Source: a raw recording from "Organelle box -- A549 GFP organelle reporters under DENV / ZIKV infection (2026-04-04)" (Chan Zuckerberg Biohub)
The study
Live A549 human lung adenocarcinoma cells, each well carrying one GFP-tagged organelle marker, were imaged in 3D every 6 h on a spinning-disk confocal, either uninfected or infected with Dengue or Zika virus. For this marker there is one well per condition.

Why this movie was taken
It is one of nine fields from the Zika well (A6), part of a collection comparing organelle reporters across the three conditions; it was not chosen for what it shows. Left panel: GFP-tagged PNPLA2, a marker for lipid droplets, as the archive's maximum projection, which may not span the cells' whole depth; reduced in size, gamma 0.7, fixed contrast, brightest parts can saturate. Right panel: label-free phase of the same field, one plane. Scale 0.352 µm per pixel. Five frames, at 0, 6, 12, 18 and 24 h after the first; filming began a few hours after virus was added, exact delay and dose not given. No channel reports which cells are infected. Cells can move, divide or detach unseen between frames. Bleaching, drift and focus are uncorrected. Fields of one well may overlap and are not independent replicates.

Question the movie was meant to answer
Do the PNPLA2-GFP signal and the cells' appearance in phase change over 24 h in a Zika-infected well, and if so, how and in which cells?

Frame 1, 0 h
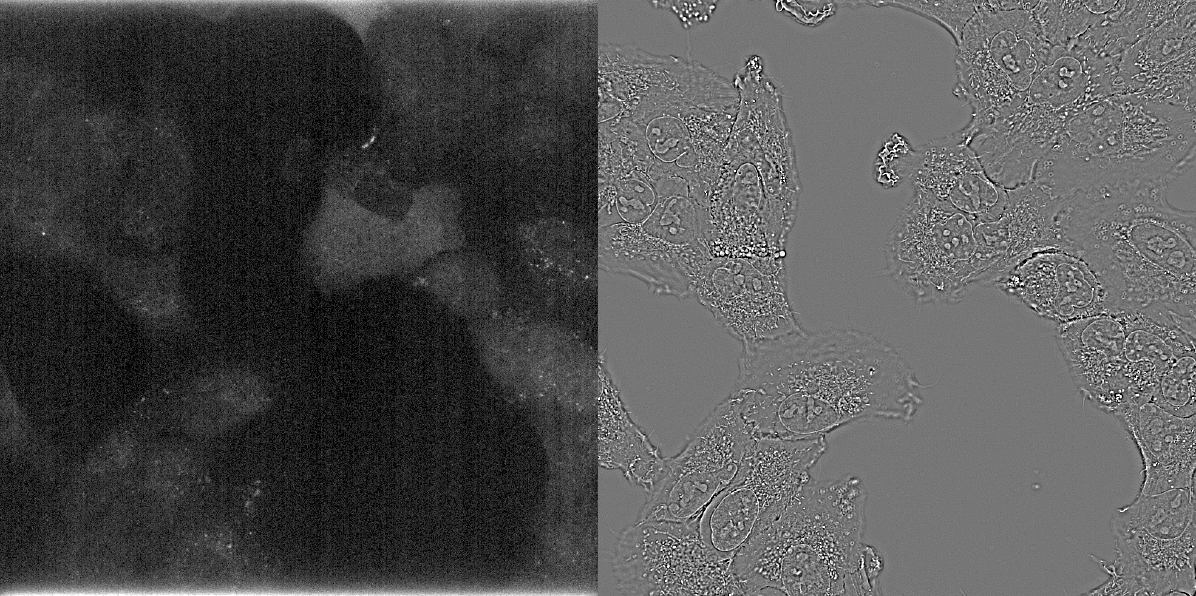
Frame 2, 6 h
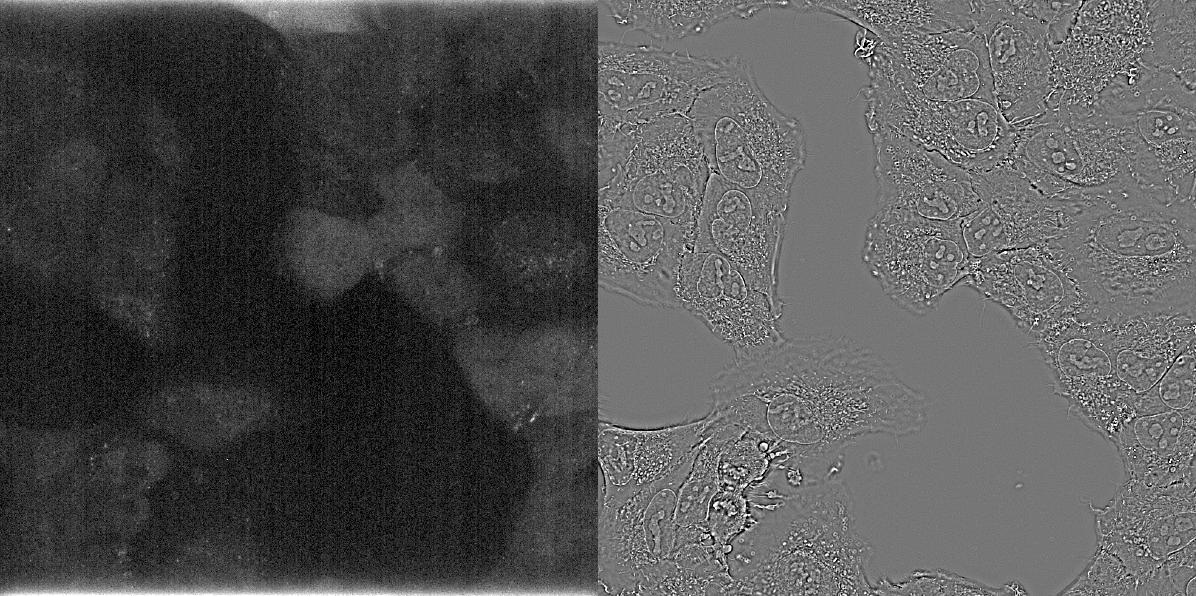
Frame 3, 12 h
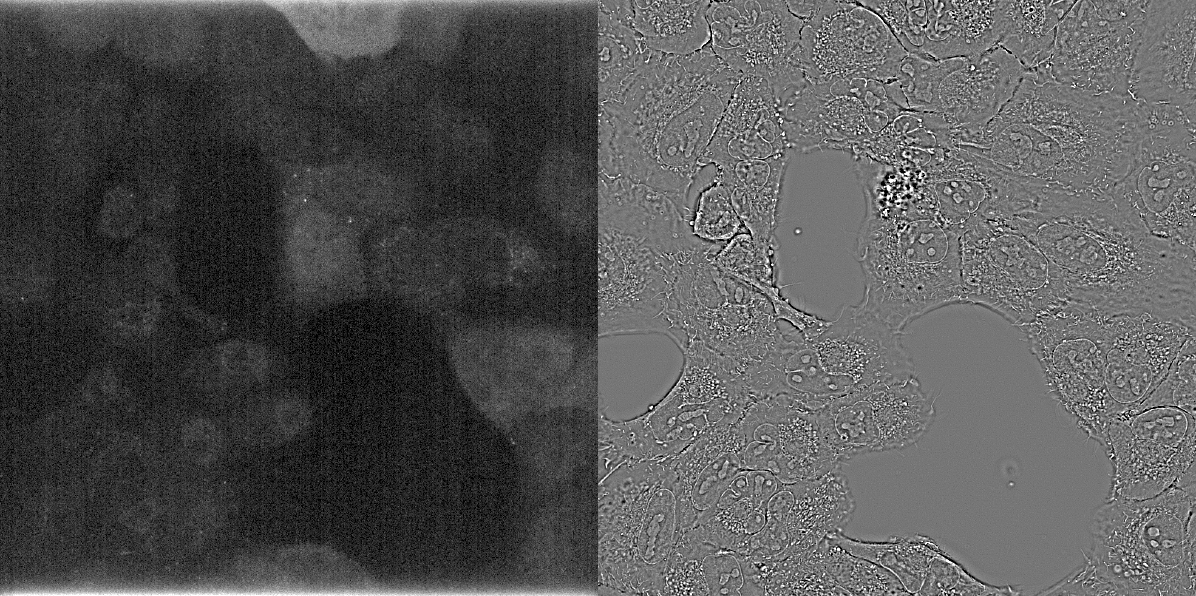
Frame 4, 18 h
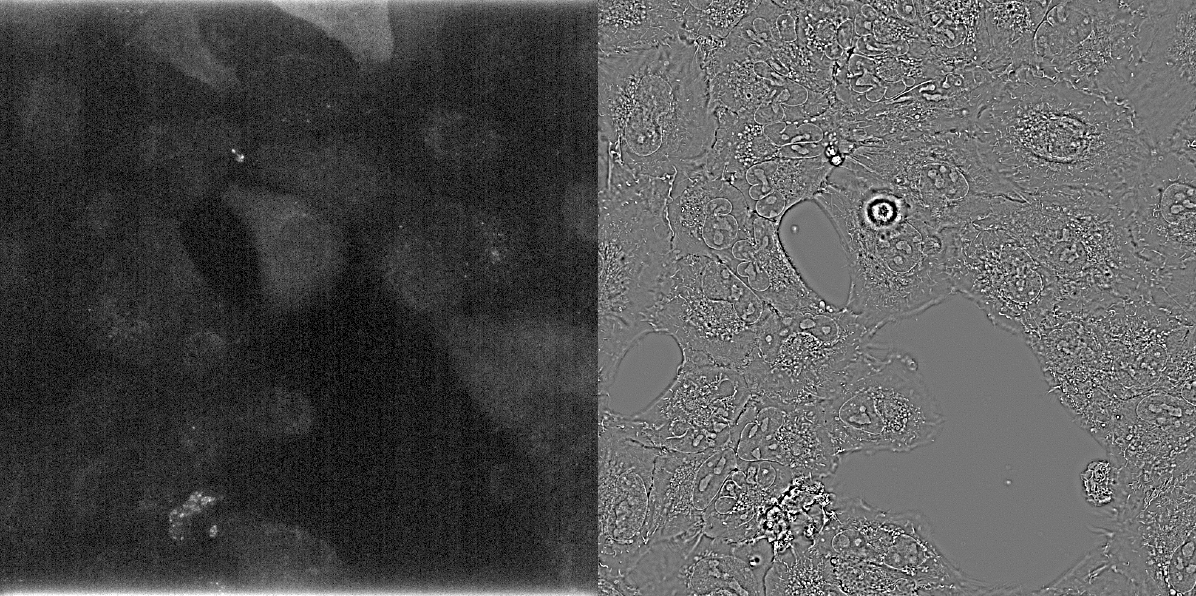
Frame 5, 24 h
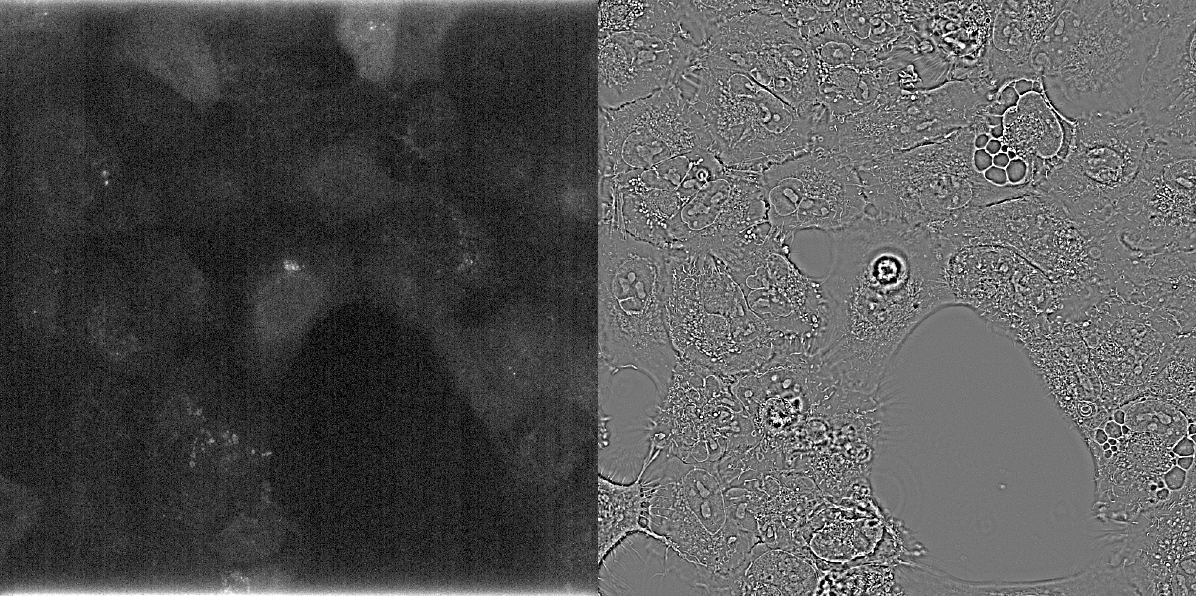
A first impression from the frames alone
Abrupt multi-vacuolation of two separated cells, with vacuoles packed as a foam. In the frames, large clear vacuoles appear between 18 and 24 h in two cells that are not neighbours. In the upper cell they press into polygonal facets yet stay separate, and the enlarged nuclear region has a strong rim. Polygonal packing implies swelling under confinement without fusion. From other work, Zika can swell ER into vacuoles (paraptosis-like); endosomal or macropinocytic swelling can look similar. The notes report vacuolated cells in two other Zika fields and none in three uninfected fields, but there is one well per condition. The link to infection is therefore probable, not proven.

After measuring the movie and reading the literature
Cells fill with foam-like vacuoles after Zika
At 24 h, one or two lung cancer cells in each of three fields from one Zika-treated well were packed with clear bubbles up to about 8 µm wide that were not seen at 18 h, but no stain shows that these cells were infected, and one cell in the dengue well held smaller bubbles.

Not tested first: no channel reports infection, ER, endosomes or lysosomes, and each condition has one well. Cause and origin are therefore inferences.

At 24 h two separated cells in this Zika field hold clusters of large clear vacuoles, and no cell was seen with them at 18 h. Outlined vacuoles span 2.2-7.6 µm, share thin bright walls and are rounded-polygonal where they touch. The lower cell can be followed by its nucleoli from flat at 12 and 18 h to foamy at 24 h. The upper cell cannot, so abrupt onset is shown in 1 of 2. Its 'enlarged nuclear region' seems to be a nucleus plus granular cytoplasm.

Foam cells recur at 24 h in 2 of 2 other Zika fields, one cell in ZIKV_0 and two in ZIKV_8, and in 0 of 2 uninfected fields, which also became crowded. The 1 of 1 dengue field has a cell with smaller vacuoles, so the effect is not Zika-specific here. Fields within a well are not independent. Counting was by eye and unblinded.

Several measurements are weak or adverse. Automatic counts at 24 h were 11, 17 and 11 for Zika, 8 for dengue, and 1 and 0 for controls, but the detector marks debris; its stricter foam rule scored 0 in the main movie and fired once at 0 h in ZIKV_8. GFP is dimmer over vacuoles than beside them in both main-movie cells (38.7 v 51.0; 45.6 v 53.5) but hardly in ZIKV_0 (46.2 v 47.2). Dim GFP would also fit a pocket outside the cell. Small dark spots occur earlier, including in one uninfected cell.

Could processing have made it? Phase is one reconstructed plane, which may sharpen walls, gives a two-dimensional view of packing and could hide vacuoles lying out of plane at 18 h. The GFP projection adds signal from above and below, which weakens the exclusion test. Neither readily creates closed compartments in a few cells beside ordinary neighbours.

The best reading is virus-associated vacuolation, about 70%; ER origin about 50%, with swollen endosomes the main rival. The nearest paper opened, a review, describes ER-derived vacuoles and paraptosis-like death with Zika; neural progenitors and myoblasts show related vacuolation. The original report could not be opened. What remains new is at most live timing and geometry in A549. 'Swelling without fusion' cannot be judged at 6 h sampling. Viral antigen with organelle markers and replicate mock wells would decide.

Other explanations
On cause: well-level stress, crowding, culture ageing or chance, about 30%. Against: two uninfected fields became crowded without foam cells. For: a single control well.
On origin: (1) ER about 50%. (2) Endolysosomal or macropinocytic swelling about 30%; identical in phase, no marker to separate them. (3) Extracellular pockets between retracting cells about 10%. For: real gaps and retraction fibres occur in these movies, ZIKV_0 has a clear gap by a retracted cell at 12 h, and some ZIKV_8 compartments follow cell edges. Dim GFP would fit pockets too. Against: outward-bulging margins and small closed compartments in the main-movie cells. (4) Other, including lipid droplets, about 10%; interiors are not bright in phase and no GFP rim was seen by eye, but the GFP is noisy.
Imaging artefact under 3% for the vacuoles' existence: neighbours in the same frame look ordinary. Single-plane phase could still affect apparent onset and shape.

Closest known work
Nearest opened: PMC6971992 (review, passages). It reports time-lapse and EM evidence of extensive ER-derived vacuoles and paraptosis-like death in Zika-infected cells. Same: vacuolated cells in a Zika culture. Differs: ER origin and infection established there; no A549 data seen in the passages.
Primary report behind it, Monel et al. 2017 EMBO J (PMC5470047): not openable; HeLa, foreskin fibroblasts and astrocytes according to PMC9555206.
PMC9555206 (opened, passages): neural progenitors, 217/247 Zika-infected cells vacuole-positive; infection scored, other cell type.
PMC7508361 (opened, passages): Zika-infected myoblasts, strong vacuolation at 48 h, caspase-independent; other cell type, EM.
PMC13288479 (opened, passages): Zika and WNV replication vesicles cluster beside the nucleus in A549; no vacuolation in passages read.
PMC9431523 (opened, passages): Zika in A549, impedance falls from about 24 hpi with rounding; no vacuoles in passages read.
PMC7349056 (opened, passage): Zika in A549, shrinkage and blebbing; different morphology.
PMC8121593 (abstract only): dengue exposure vacuolates monocytic phagocytes.
Left as new: at most the live 18-24 h timing and foam-like geometry in A549, which the passages read do not describe.

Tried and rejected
Detector 1 missed most visible vacuoles. Detector 2 separated fields by total count, but its foam rule failed on the main movie and fired at 0 h in ZIKV_8. Outlines in a check are partial (2 vacuoles in DENV_3, 5 in ZIKV_8, 8 in ZIKV_0) and some may be spurious; used only for sizes and GFP. Enlarged nucleus: not supported. Zika specificity: dropped because of the dengue cell. Swelling without fusion: untestable. 'None before 24 h' applies to foam cells only: ZIKV_0 has one cell with a small dark compartment at 18 h, DENV_3 has small dark vesicles by nuclei at 12-18 h, and uninfected_3 shows a few small dark spots in a cell at 12 h (not measured). Ambiguous retracted or rimmed cells at the bottom of the main field and ZIKV_8 were not counted. Total cells per field were not counted, so no rate is given.

